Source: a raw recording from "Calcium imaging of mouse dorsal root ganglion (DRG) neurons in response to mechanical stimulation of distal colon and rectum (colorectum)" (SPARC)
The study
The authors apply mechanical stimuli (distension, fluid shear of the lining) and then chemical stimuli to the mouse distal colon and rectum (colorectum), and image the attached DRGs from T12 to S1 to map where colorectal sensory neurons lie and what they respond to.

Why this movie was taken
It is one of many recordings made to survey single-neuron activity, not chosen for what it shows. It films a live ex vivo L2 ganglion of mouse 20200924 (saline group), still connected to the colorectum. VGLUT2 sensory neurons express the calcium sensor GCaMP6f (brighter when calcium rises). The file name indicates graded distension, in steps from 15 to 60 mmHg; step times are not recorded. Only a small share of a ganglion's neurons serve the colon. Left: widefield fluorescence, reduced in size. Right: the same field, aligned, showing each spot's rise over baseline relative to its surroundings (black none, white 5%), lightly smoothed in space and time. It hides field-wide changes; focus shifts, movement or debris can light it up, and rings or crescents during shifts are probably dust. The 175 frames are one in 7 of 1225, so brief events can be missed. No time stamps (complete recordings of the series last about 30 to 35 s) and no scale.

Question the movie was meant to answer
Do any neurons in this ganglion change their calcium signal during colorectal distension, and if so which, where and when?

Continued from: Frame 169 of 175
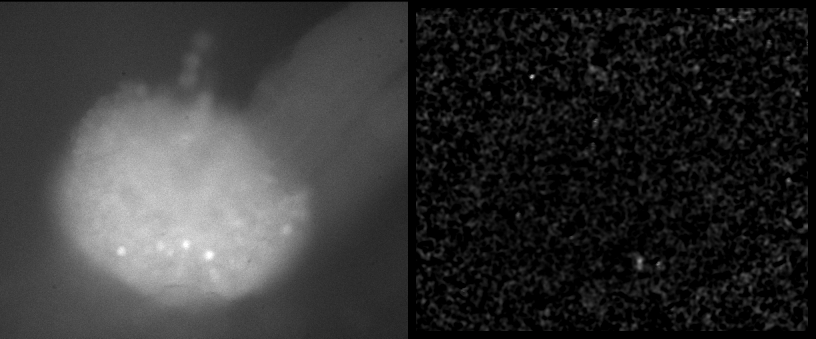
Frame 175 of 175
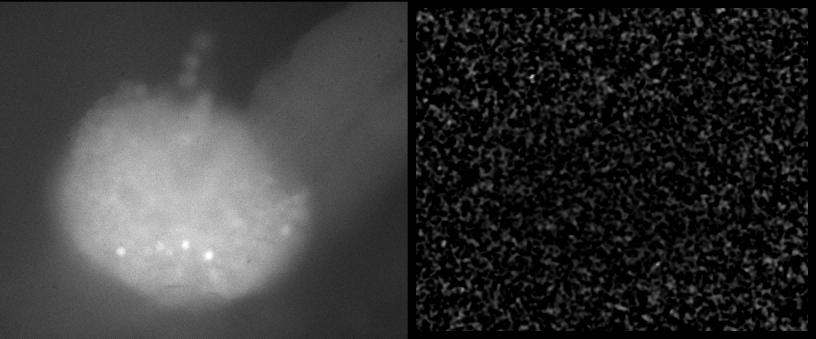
The dim neuron, beside the brightest marginal soma, finishes clearing its calcium and is silent as the recording ends. Its patch is barely above the grain at frame 170 and essentially gone from 171 onward, so the strong burst was back to baseline about a second after its peak, if the recording has the usual length. The neighbouring dust point stays lit and even sharpens slightly near the end while the neuron's patch is gone, again separating calcium from movement. The coarser grain at 175 spans the whole field and is probably less smoothing at the recording's end.

Overall, one convincing cell fires in repeated events and a weaker, single-event candidate lies beside the trunk, while the other visible somata show no convincing response. Such sparseness fits the small colonic share of an L2 ganglion. Four growing, evenly spaced displacements of the ganglion probably mark the four pressure steps. Against them, the dim neuron fired little in the first three, more in the rest after the third, through most of the fourth, and most strongly about seven seconds after the fourth had ended. That pattern is not a graded stretch response. Ongoing activity, perhaps heightened after strong distension, is the better reading.

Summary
Colonic afferents have stretch-sensitive endings in the gut wall and somata in the ganglion. Spikes reaching a soma open calcium channels, and GCaMP6f reports the entry. In this L2 ganglion, nearly all visible neurons stayed quiet.

The ganglion was displaced four times, at frames 10–32, 41–64, 74–97 and 106–130, each time further. These are probably the four pressure steps (15, 30, 45, 60 mmHg): three other distension recordings, one from another mouse, share most or all of this timing, and a mucosal-shear recording shows no such shifts. An earlier study used 5-s steps (PMC6513768), which makes a frame about 0.2 s.

The dim neuron just trunk-side of the brightest marginal soma fired briefly at 22–24, 36–37, 39–42 and 89–91. It rose at 97, peaked near 5% at 101 (about 21 s), and fired repeatedly through the fourth displacement until about 126. It fired again at 149–151 and 154–156, then gave its largest rise, about 10%, at 165 (about 34 s), back to baseline by about 171. The bright neuron beside the trunk showed one weak, diffuse rise of about 2% at 47–53.

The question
The movie answers this partly. At least one neuron changes its calcium signal: the dim cell trunk-side of the brightest marginal soma. The evidence is best at 97–104 and 158–169, when the tissue was mostly at rest, and at 106–126, when the signal fluctuated while the displaced ganglion held still. The neuron beside the trunk is a weaker candidate. A spot near the margin opposite the trunk at 139–144 is unconvincing.

Distension probably did not drive the cell in a simple way. It was active in few frames of the first three probable steps and most of the fourth, but also throughout the rest before the fourth, and most strongly about seven seconds after the last. At the same site in another recording of this ganglion, nothing fired, although focus may differ. The step times are inferred, and sparse sampling, widefield blur and deep cells mean other responders could have been missed.

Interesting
1. The dim neuron became much more active from the end of the third probable step. Strong stretch may have left its ending hyperexcitable, or it may fire spontaneously and not serve the colon at all. I am fairly sure of the firing and its order, unsure of the cause. Testing: align all 1225 frames with recorded pressure, record a long baseline, randomise the order of steps, and trace the cell from the colon.

2. The most active neuron was barely brighter than its surroundings at rest (about 4%), whereas bright somata (20 to 30% above theirs) mostly never responded. Resting brightness may reflect sensor level or injury-raised calcium rather than activity. I am confident of the contrast in this movie, but one cell cannot show a rule. Testing: compare resting brightness with responses across ganglia, using a calcium-insensitive reference label and an injury marker such as ATF3.

3. Distension probably pulls the ganglion through its nerve, further at each step, so the movement itself may record when pressure changed. I am confident of the four displacements and fairly confident of their cause. Gut contraction is a less likely cause, because an earlier study with this kind of preparation already had nifedipine in the bath (PMC6513768). Testing: record pressure with the images, and repeat the steps with the nerve slack or cut; the displacement should vanish while the pressure trace stays.

